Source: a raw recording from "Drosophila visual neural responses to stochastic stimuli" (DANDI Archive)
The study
The authors alter ion channel expression in single cell types of the fly's motion-detection circuit and ask how the timing of excitatory and inhibitory inputs sets the speed tuning of direction-selective T4 (light edge) and T5 (dark edge) neurons. T4 is excited by Mi1 and Tm3 and inhibited by Mi4 and the amacrine cell CT1.

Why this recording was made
It is one of many, from flies with different manipulations and their genetic controls. This living female carries RNAi against the calcium channel cacophony in CT1. T4 and T5 in the optic lobe express GCaMP6f (brighter when calcium rises). Left: fluorescence at fixed contrast; right: dF/F against each pixel's 25th percentile in the clip, -92.1% (black) to +665% (white). The session included sine-wave gratings, but what was shown and when is not stored. The clip is the first 780 of 12,762 raw frames, 4 averaged per frame: 195 frames, 0 to 59.69 s at a stated 13 Hz (the series header says 3 Hz). Frames appear already motion-corrected; 85 strongly shifted raw frames were moved back, leaving black margins and jumps. Horizontal stripes or uniform flicker are probably stray stimulus light. No scale; orientation uncertain. The clip was not chosen for its content and may be uneventful.

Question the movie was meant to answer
Does calcium in T4 and T5 change during the clip, and if so where, when and for how long?

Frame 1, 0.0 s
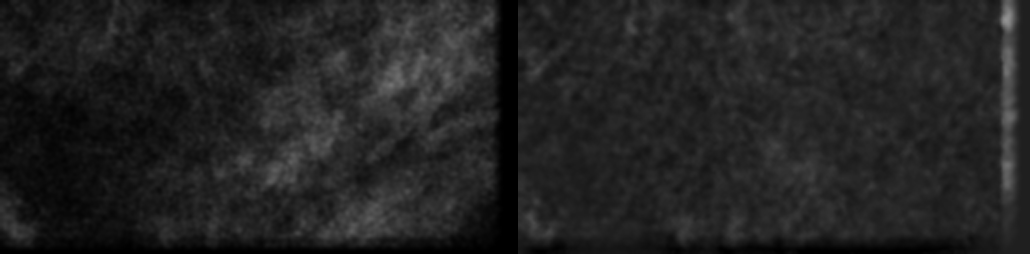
T4 and T5 neurons compute the direction of local motion in the fly's optic lobe, T4 for light edges and T5 for dark ones. Each T4 dendrite in the medulla receives excitation from Mi1 and Tm3, offset in space and time from inhibition by Mi4 and CT1. From other work, an edge moving in the preferred direction excites the cell before this inhibition arrives, while opposite motion brings inhibition early enough to cancel the excitation. The axons then sort by preferred direction into four lobula plate layers. Here RNAi against cacophony should reduce voltage-gated calcium entry at CT1's terminals and so probably weaken its GABA release, which could alter the speeds T4 and T5 prefer. The frame alone cannot show whether the knockdown worked.

At the start, T4/T5 calcium sits close to its resting level: dF/F is nearly uniform and near zero, with only faint, grainy patches that I cannot separate from noise. Resting GCaMP6f fluorescence marks neuropil as diffuse oblique bands without resolvable cell bodies, probably T4/T5 processes in or near the lobula plate, though the compartment is uncertain. The intense strip in dF/F lies in the motion-correction margin, so it does not report neuronal activity.

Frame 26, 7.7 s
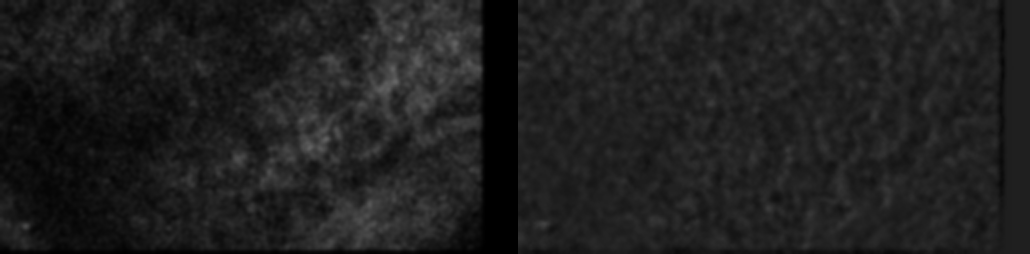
T4 and T5 stay near their calcium baseline for most of these 7.7 s, but one thin, shaft-like neurite in the dim neuropil is active at the start. It brightens from about 0.6 s, roughly triples its resting fluorescence at 0.9 s and fades over about 2 s, reaching baseline by 3.4 s. The tissue moves little and the neighbouring dim neuropil stays flat, so this is probably a real transient in one or a few cells, although a focus change cannot be excluded. The other fine streaks, light beside dark along the texture of the brighter neuropil, fit slight brain movement better.

In other work, a grating drifting in the preferred direction drives calcium up throughout the matching lobula plate layer while it moves, so most of these cells are probably receiving little effective motion input. There may be no moving pattern, or it may miss their receptive fields or preferred direction. This quiet does not reveal the effect of the CT1 knockdown: dF/F is scaled to each pixel's own baseline, so it would hide a steady calcium offset caused by weakened inhibition.

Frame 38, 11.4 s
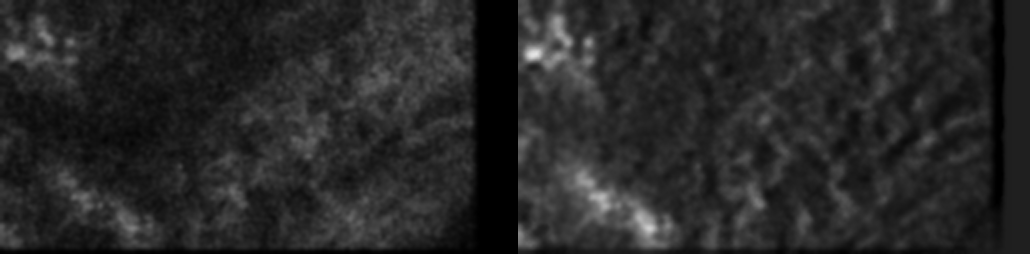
T4 and T5 leave their quiet baseline at about 9 s: calcium rises in separate patches of dimly resting neuropil rather than across the whole population. A lower patch and a fainter upper group appear almost together. The lower patch is strong from 9.8 to 10.8 s and creeps toward the brighter neuropil, while the upper group moves the other way and by 10.8 s is a few spots at the edge of view. At 11.1 s further neurites light along that outer edge, and by 11.4 s activity is heading back in: an oblique band lies inward of them and the upper group has widened, several-fold above baseline. T4/T5 arbors are known to be retinotopic, so this succession probably reflects a moving pattern exciting neighbouring columns in turn. Stimulus timing is not stored, but recordings from other flies, genetic controls included, also become active at about 8 to 10 s, which favours a shared visual stimulus over spontaneous activity or an effect of the CT1 knockdown.

A thin, winding process flares in the brighter neuropil at 10.8 s and is largely gone by 11.4 s, possibly a single neurite's transient or one briefly crossing the focal plane. The mixed light and dark streaks around it fit slight tissue movement, but movement poorly explains the compact patches.

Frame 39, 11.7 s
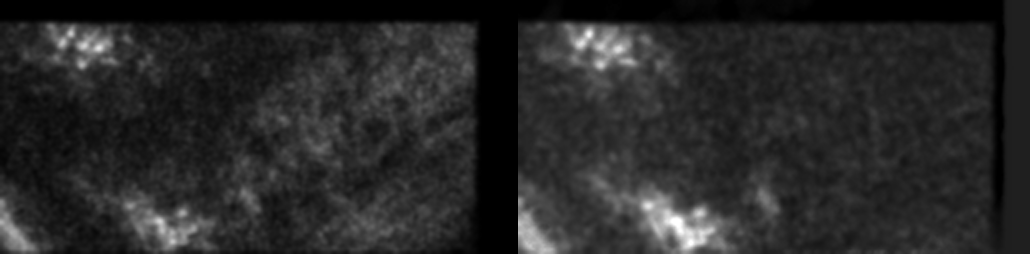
T4/T5 calcium activity is now travelling through the neuropil, which strengthens the moving-pattern reading. Within one 0.3 s step, the upper punctate group and the lower oblique band both advance in the same direction, toward the brighter neuropil. Neurites newly reached rise to several-fold above baseline, while those just passed keep only a weak trail as calcium is cleared. A second band enters at the lower corner behind the first.

The frame was realigned here, but the resting neuropil moves far less than the patches, so tissue shift alone cannot explain their advance. The fine streaks in that neuropil have largely vanished, supporting the earlier view that they came from movement.

The trailing band suggests a periodic stimulus, perhaps a grating, exciting successive retinotopic columns; at this pace, bands would pass a point roughly once per second. Most of the brighter neuropil stays flat, possibly because it belongs to another compartment, direction preference or part of visual space.

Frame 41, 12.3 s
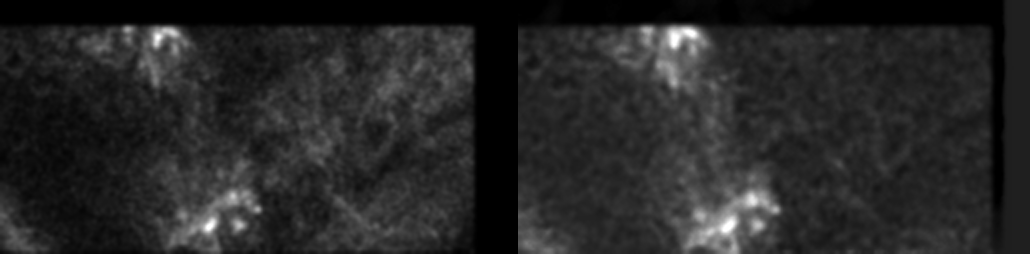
T4/T5 activity keeps passing from one set of neurites to the next, and the two patches now look like parts of one wavefront. The upper group and the lower band advance together toward the brighter neuropil, and by 12.3 s a weak dF/F rise bridges the dim neuropil between them. One elongated edge or bar crossing a retinotopic array would probably do this, with the weaker middle reflecting fewer or less responsive arbors in the focal plane.

The lower band shows sequential recruitment: its compact core peaks at 12.0 s while a neighbouring arc of neurites is only faintly active; 0.3 s later the core has dimmed and that arc is bright with varicosity-like spots. Such quick local decline suggests brief calcium entry followed by clearance.

The band in the lower corner fades in place instead of following, which weakens my earlier periodic-grating reading and its once-per-second estimate. The brighter neuropil remains mostly flat.

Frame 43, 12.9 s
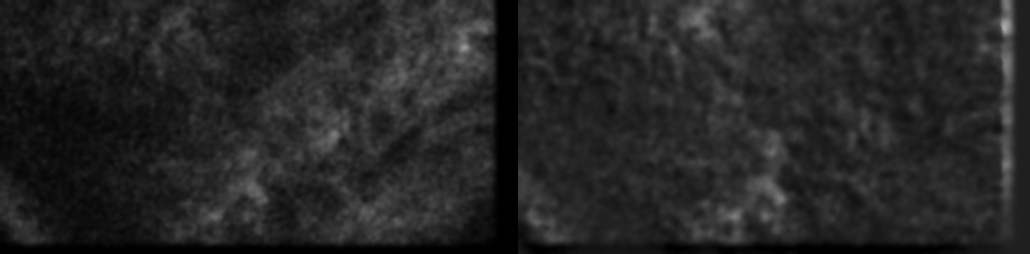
T4 and T5 calcium is now falling along most of the wavefront, as the neurites driven at 12.3 s lose their signal with little new recruitment ahead. The decline follows the order of activation: by 12.6 s the trailing core of the lower band has dimmed sharply while the varicosity-like arc at its front is still bright, and by 12.9 s that arc and the upper group are only modestly above baseline.

Losing much of the signal in about 0.3 s is close to GCaMP6f's own known decay, so calcium entry probably stopped abruptly and clearance took over. The 12.9 s frame was realigned and may have changed focus, which could exaggerate the last step, but the earlier drop came without such a jump.

A faint patch just beyond the arc may be the wave's weak continuation. Otherwise the front fades at the border of the brighter neuropil, perhaps because the stimulus ended or left these cells' receptive fields. That neuropil's high resting fluorescence could also hide a small rise in dF/F.

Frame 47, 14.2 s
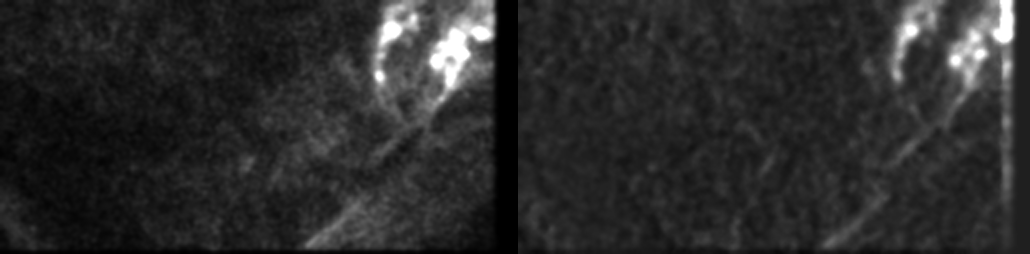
A few neurites inside the previously flat, brighter neuropil now fire a strong calcium response, just as the earlier wavefront finishes decaying to near baseline by 13.5 s. One varicosity near the upper corner, already faintly lit at 12.9 s, strengthens and is joined by neighbours through 13.8 s. Calcium then jumps by 14.2 s to several-fold above baseline across the cluster, a second beaded branch and a thin shaft leading from their apparent junction along the neuropil border.

The varicosities keep their positions as they brighten, so tissue movement is an unlikely cause. Near-simultaneous filling of branches and shaft probably reflects depolarization spreading through one or a few neurons, with calcium entering mostly at the swellings, likely presynaptic boutons.

This neuropil is therefore responsive, and its earlier flatness was not simply hidden by high resting fluorescence. The same stimulus may have reached these cells' receptive fields, but the intervening tissue stays quiet, so a separate event is also possible.

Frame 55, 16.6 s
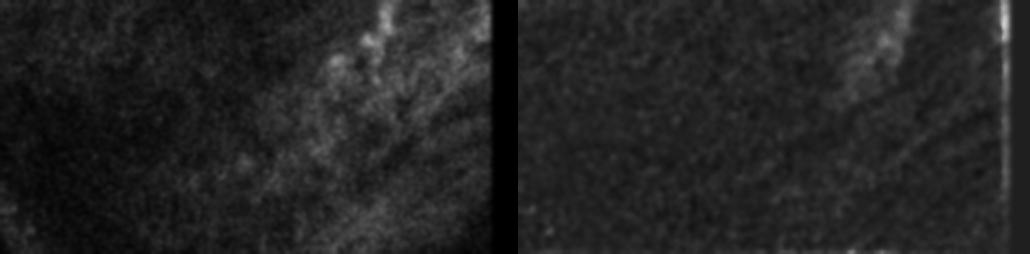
T4/T5 calcium is now clearing from the active boutons, but at different times in each branch. The corner cluster, which lit first, is still strong at 14.5 s and has fallen to little more than a third of its peak by 15.1 s. The second beaded branch stays bright through 15.4 s, while varicosities on its far side, only beginning to rise at 14.5 s, peak at 14.8 s and then fade. By 16.6 s only weak activity remains there.

This staggered timing corrects my earlier idea of depolarization filling a single neuron or just a few coupled branches: these are more likely terminals of separate T4/T5 neurons. As the shaft dims, it resolves into several fine neurites, consistent with axons bundled in one tract.

Activity thus moves away from the corner, back toward the dim neuropil and roughly opposite to the earlier wavefront. A pattern crossing neighbouring receptive fields would probably do this, perhaps in cells with another preferred direction. Some streaking along the tract suggests movement, but the boutons fade in place.

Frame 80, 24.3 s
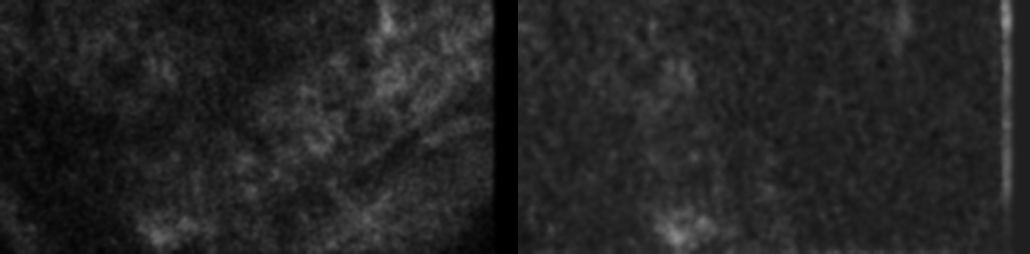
T4/T5 calcium keeps passing between terminals along the edge of the brighter neuropil, first away from the corner and then back, before a second front enters the dim neuropil. A faint arc at 17.8 s becomes an intense, hooked neurite by 18.8 to 19.1 s, nearly six-fold above baseline, and is gone by 20.3 s. Boutons nearer the corner are then active through 21.8 s, and the end of the second beaded branch from 22.5 to 24.0 s; the corner cluster itself stays at baseline. This walk takes several seconds and the other flies show no consistent sweep then, so slow, local or spontaneous drive is as likely as reversing motion.

From 23.4 s the outermost neurites of the dim neuropil flare along an arc at the edge of view. Within about 0.6 s activity has run inward to the lower patch, which peaks at 24.0 s and is already falling at 24.3 s as a weaker upper group and a faint rise between them appear. This inward run repeats the first wavefront's direction about 12 s on. Other flies, including controls without the knockdown, show sweeps at both times, so a shared moving stimulus probably drives both and neither needs the CT1 knockdown.

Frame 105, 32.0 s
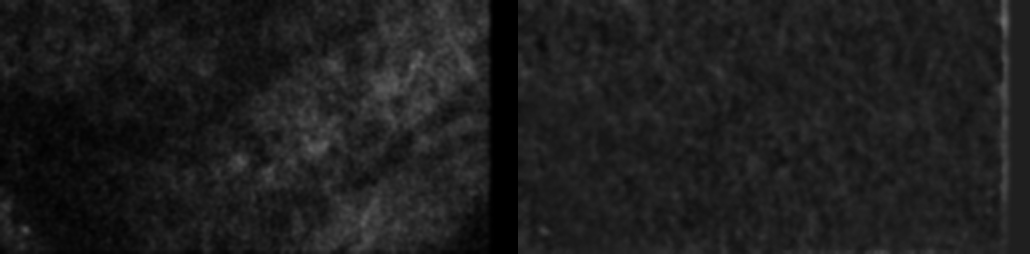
T4/T5 neurons repeat much of their earlier activation sequence, then return to baseline. The dim neuropil's lower patch advances toward the brighter neuropil between 24.3 and 25.2 s, while the upper group shifts the same way and a winding neurite lights beside it. The lower patch then holds, weaker than its 24.0 s peak, until 26.8 s and fades by 27.4 s. From 26.5 s the second beaded branch flares, almost five-fold above baseline at 26.8 s, with branching neurites below it and a separate patch at the far border of the brighter neuropil; the corner cluster responds only weakly. The first wavefront and the terminals came in this order about 12.5 s earlier, so a recurring stimulus probably drives both.

The frames from 26.5 to 27.1 s are displaced and streaked, so a focus change may exaggerate the flare. Similar displacement near 11 s did not light the border patch, which therefore probably contains responding neurites.

Little calcium remains by 28.3 s, and dF/F is flat from 29.5 to 32.0 s. The first response was instead followed by several seconds of activity between terminals. Background fluorescence in the darkest tissue, raised since the first wavefront, has also fallen back here and in the other flies; if that is stray stimulus light, the screen has probably gone dark.

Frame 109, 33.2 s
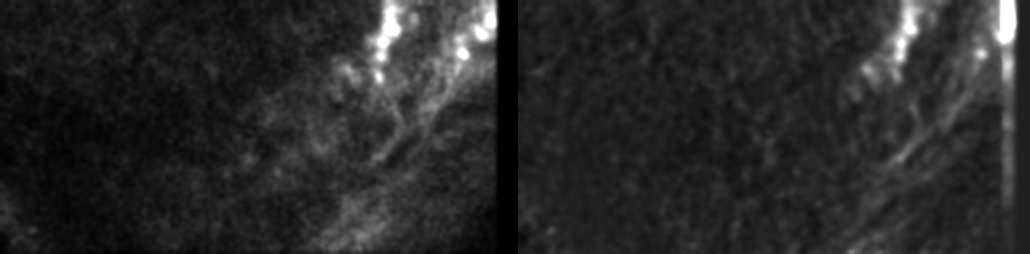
T4/T5 terminals along the brighter neuropil are firing again after at least 2.5 s with little sampled activity. The corner boutons rise faintly at 32.6 s, then calcium surges by 32.9 s in them and in the second beaded branch. By 33.2 s, this branch's farther varicosities have brightened and fainter ones have lit beyond them, while parts of the corner branch have dimmed. The activity again moves away from the corner, as it did from 14 to 16 s, but within about 0.6 s.

A fine neurite now links the second branch to the tract, beside the corner branch's own shaft. This fits bundled axons of separate neurons, though branches of one axon remain possible. Small tissue shifts may add to the tract's streaks, but not to the boutons' large rise.

The dim neuropil stays flat, so these terminals do not need a wavefront there first. This weakens my earlier link between the two as one fixed sequence: a different stimulus direction or position probably drives this response.

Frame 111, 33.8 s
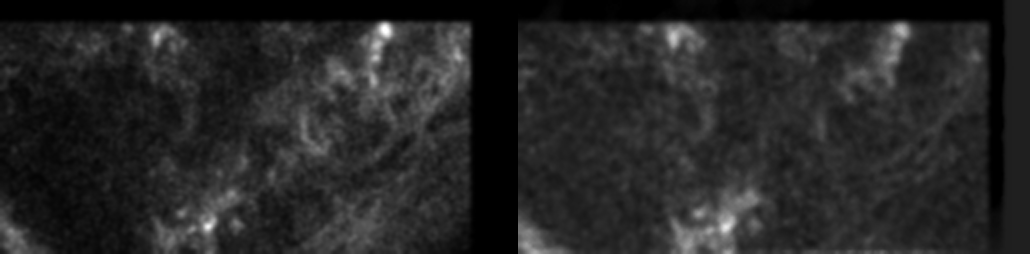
T4/T5 activity is switching on in the dim neuropil while the terminals along the brighter neuropil are still clearing calcium. The lower patch is faint at 33.5 s and several-fold stronger by 33.8 s, when the upper group and a winding neurite trailing from it also light up. The frame was displaced before 33.5 s but holds nearly the same position afterward, so the shift itself does not explain this rise, though a focus change could contribute, especially to the brightening at the tissue's far edge. Displacement also hides some corner boutons, but the one still visible and the second branch dim further from 33.5 to 33.8 s, consistent with clearance.

The order reverses that of the first response, when the dim neuropil led. A pattern moving the other way could do this, but the patches have not yet shown an advance. I separated the terminals from the dim neuropil too firmly at 33.2 s: their responses now overlap, so one stimulus may drive both.

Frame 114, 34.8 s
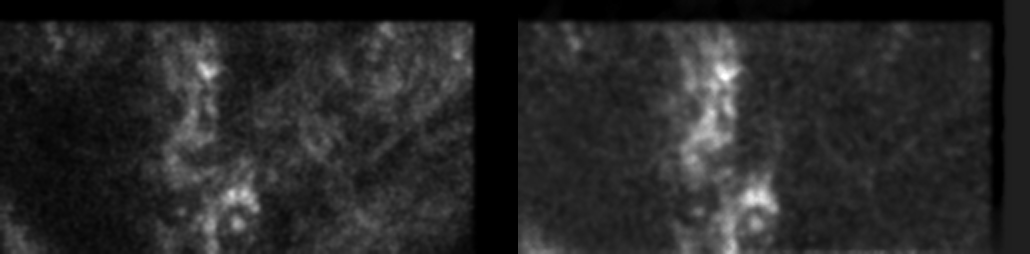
T4/T5 calcium fills the inner part of the dim neuropil as an elongated front, while the terminals along the brighter neuropil finish clearing. The lower patch edges toward the brighter neuropil: its rear dims after 34.2 s, and the forward arc stays bright through 34.8 s. In the upper group, the first cluster fades as neurites ahead of it flare, one varicosity peaking at 34.5 s and weakening within 0.3 s. Activity also extends along branching neurites toward the lower patch, nearly closing the gap by 34.8 s.

These small steps match the first wavefront's direction, but the larger order is reversed: terminals fired first and the dim neuropil followed. The direction of the driving pattern is therefore unsettled, and a local step need not reveal it. The middle arbors also respond strongly here, so their weak signal at 12.3 s does not mean that they are sparse or unresponsive; the stimulus or focal plane may have differed. A small realignment at 34.5 s cannot explain such selective recruitment. The patch at the far edge dims in place; it is the same lower-corner band that lit during the first wavefront.

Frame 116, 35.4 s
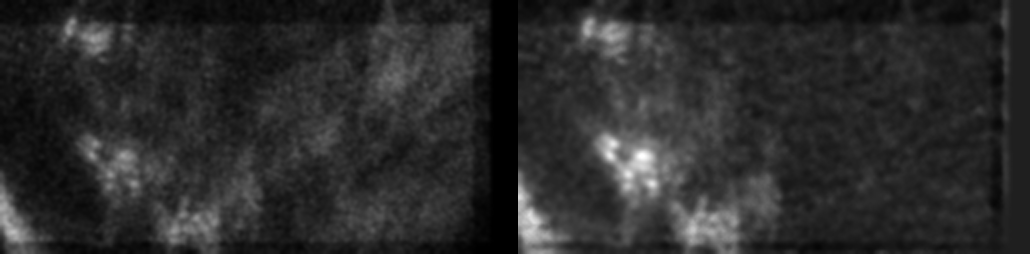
T4/T5 activity now runs outward: within about 0.6 s it moves through the dim neuropil away from the brighter neuropil, opposite to the small inward steps just described. By 35.1 s the branching neurites and their brightest varicosity have lost most of their calcium, while a row of bouton-like spots on their far side lights up. By 35.4 s activity has stepped to varicosities farther out and to a new upper cluster. The lower patch follows, its side away from the brighter neuropil flaring as its forward arc dims.

Resting neuropil barely moves between 34.8 and 35.1 s, so tissue shift cannot explain this; the 35.4 s frame is realigned and blurred, making its last step less certain. Taken with the terminals that fired first, activity since 32.6 s has crossed from the brighter neuropil to the outer dim neuropil, the reverse of the first wavefront. A pattern moving the opposite way probably drives it, perhaps through neighbouring cells with the opposite preferred direction, though weakly tuned cells could also respond both ways. The other flies, controls included, also sweep in reverse at this time, so opposite-direction activity is not evidence that the knockdown weakened selectivity.

The far-edge patch, which I described as fading, recovers by 35.1 s, before the front reaches it, so it may answer another part of the stimulus.

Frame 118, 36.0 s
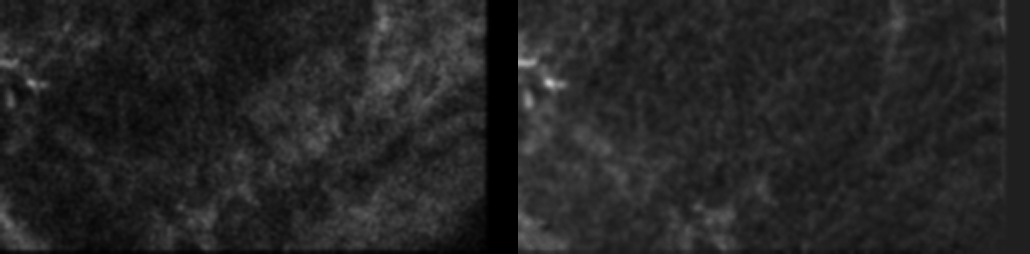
T4/T5 activity finishes its outward run and then falls away, supporting the direction I described at 35.4 s. By 35.7 s the bouton-like spots driven last have lost about half their signal, while neurites farther out, at the edge of view, become strongly active, and a thin process now links them to the fading upper cluster. By 36.0 s those outermost neurites are the main remaining signal in the dim neuropil and are themselves weakening. The neuropil behind them is close to baseline, with a weak remnant in the lower patch, while the end of the second beaded branch is slightly active. A pattern leaving these cells' receptive fields, or stopping, would probably end calcium entry in this order.

The first step follows a realigned, blurred frame, so a focus change may have revealed the fine processes and exaggerated the drop. The second step involves little displacement, making clearance the better explanation. The far-edge patch stays bright through 35.7 s and fades with the outer neurites, so it may share their late drive despite its earlier recovery.

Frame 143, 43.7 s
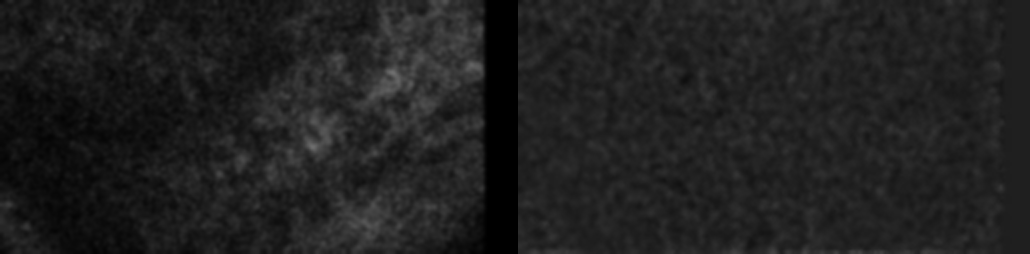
T4/T5 neurons wind down in the dim neuropil, but small responses recur at its outer edge and in the terminals before the cells fall quiet. The outermost neurites nearly clear by 36.6 s, then brighten again to about half their former signal between 36.9 and 37.8 s and once more, weakly, at 38.8 s; they are hard to tell from noise by about 41 s. Such rebounds do not fit a single calcium load being slowly cleared: renewed input is more likely, although a small focus change could hide and reveal these thin processes. The lower patch fades steadily to baseline by about 38.5 s.

The end of the second beaded branch also responds in pulses, roughly two-fold above baseline at 36.6 s and again, more weakly, from 39.1 to 40.3 s, lingering to about 41 s. It brightens at an almost fixed place while the neuropil around it stays flat, so these are probably real bouton events. They resemble the slow activity among terminals that followed the first wavefront.

From about 41.8 to 43.7 s dF/F is flat while resting neuropil stays visible, so loss of focus does not explain the quiet. The cells probably receive little effective motion input.

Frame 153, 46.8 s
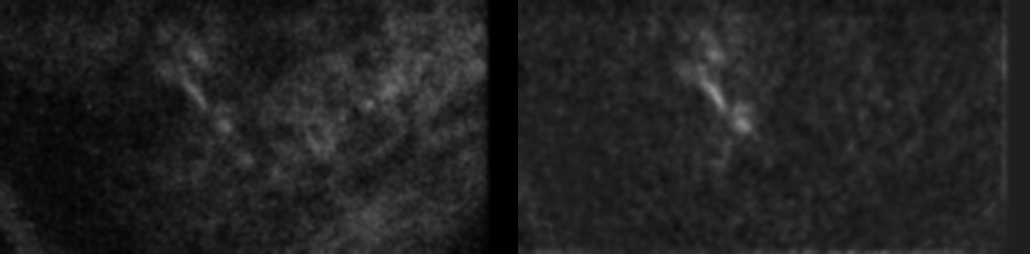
T4/T5 neurons break several seconds of quiet first in the terminals, then in one chain of neurites in the dim neuropil. At 44.9 s a few bouton-like spots at the corner of the brighter neuropil light up, about 1.7 times as bright as before, and a neurite below the second branch follows at 45.2 s; both are nearly gone by 45.8 s. The tissue is not visibly displaced at 44.9 s, so these are probably real, though streaks at 45.2 s show some movement.

At 46.5 s a single swelling nearest the brighter neuropil rises, and by 46.8 s a straight shaft and a punctate cluster beyond it are also active, several-fold above baseline. The shaft lies where a neurite was briefly active in the first 3 s. Their alignment suggests one neuron or a few adjacent ones. They brighten in raw fluorescence while resting neuropil moves only slightly, so tissue shift is an unlikely cause.

The order, terminals and then inner dim neuropil outward, matches the start of the burst near 33 s, so a pattern moving the same way probably drives both. The lower patch, which took part in the earlier wavefronts, stays flat so far.

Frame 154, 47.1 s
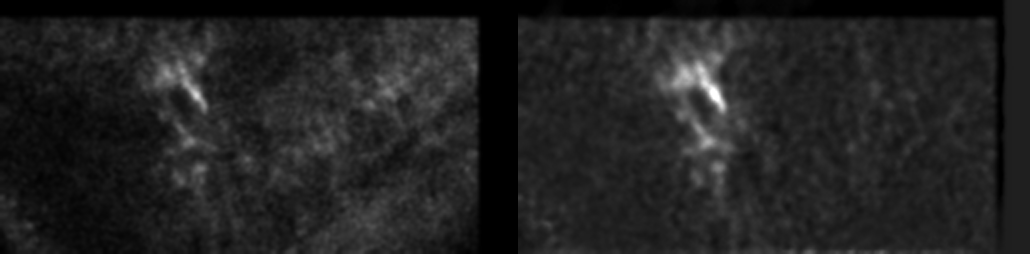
T4/T5 calcium activity is spreading sideways through the dim neuropil, away from the brighter neuropil. Within 0.3 s the straight shaft strengthens markedly and the cluster at its outer end brightens and widens. A second neurite, roughly parallel to the shaft on its far side, lights up together with a branch point and bouton-like spots reaching toward the lower patch, which itself stays near baseline. Meanwhile the swellings nearest the brighter neuropil, which led the response, lose about half their signal.

Opposite changes in the shaft and swellings weaken my idea that they belong to one neuron; separate neighbouring cells, driven in turn, are more likely. The direction matches the outward run near 35 s, so a pattern moving the same way could drive both.

This frame was realigned. The shaft keeps its place in the tissue, so lateral shift does not explain its rise, but a focus change could exaggerate the swellings' loss and the new processes' appearance.

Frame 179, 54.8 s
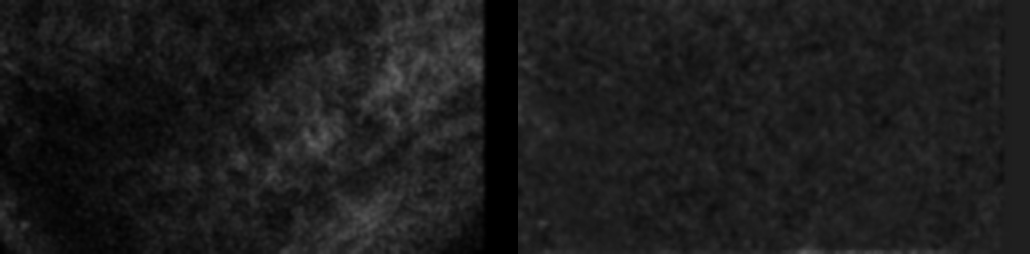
T4/T5 activity completes its outward spread, then clears and falls quiet. From 47.1 to 47.7 s branching neurites light farther from the brighter neuropil as the shaft slowly dims, and by 48.0 s faint signal reaches the outer edge of view. A compact patch at the lower edge, flat at 47.1 s, rises at 47.7 s and peaks near 48.3 s. It probably belongs to the earlier lower patch and joined late, so one pattern crossing successive receptive fields could account for the whole series. Other flies, controls included, are active at the same time, most of them with sweeps in this same reversed sense.

A patch inside the brighter neuropil, below the second beaded branch, also rises at 47.7 s and stays weakly active to 49.2 s, outside this outward order; it may hold cells with another preference or part of visual space. The lower-edge patch is near baseline by 49.8 s.

The shaft keeps a faint trace in place until 51.1 s, far longer than GCaMP6f's own decay, so a large calcium load or weak residual input is likely. From 52.3 to 54.8 s dF/F is nearly flat while resting neuropil stays visible, so the cells probably receive little effective motion input.

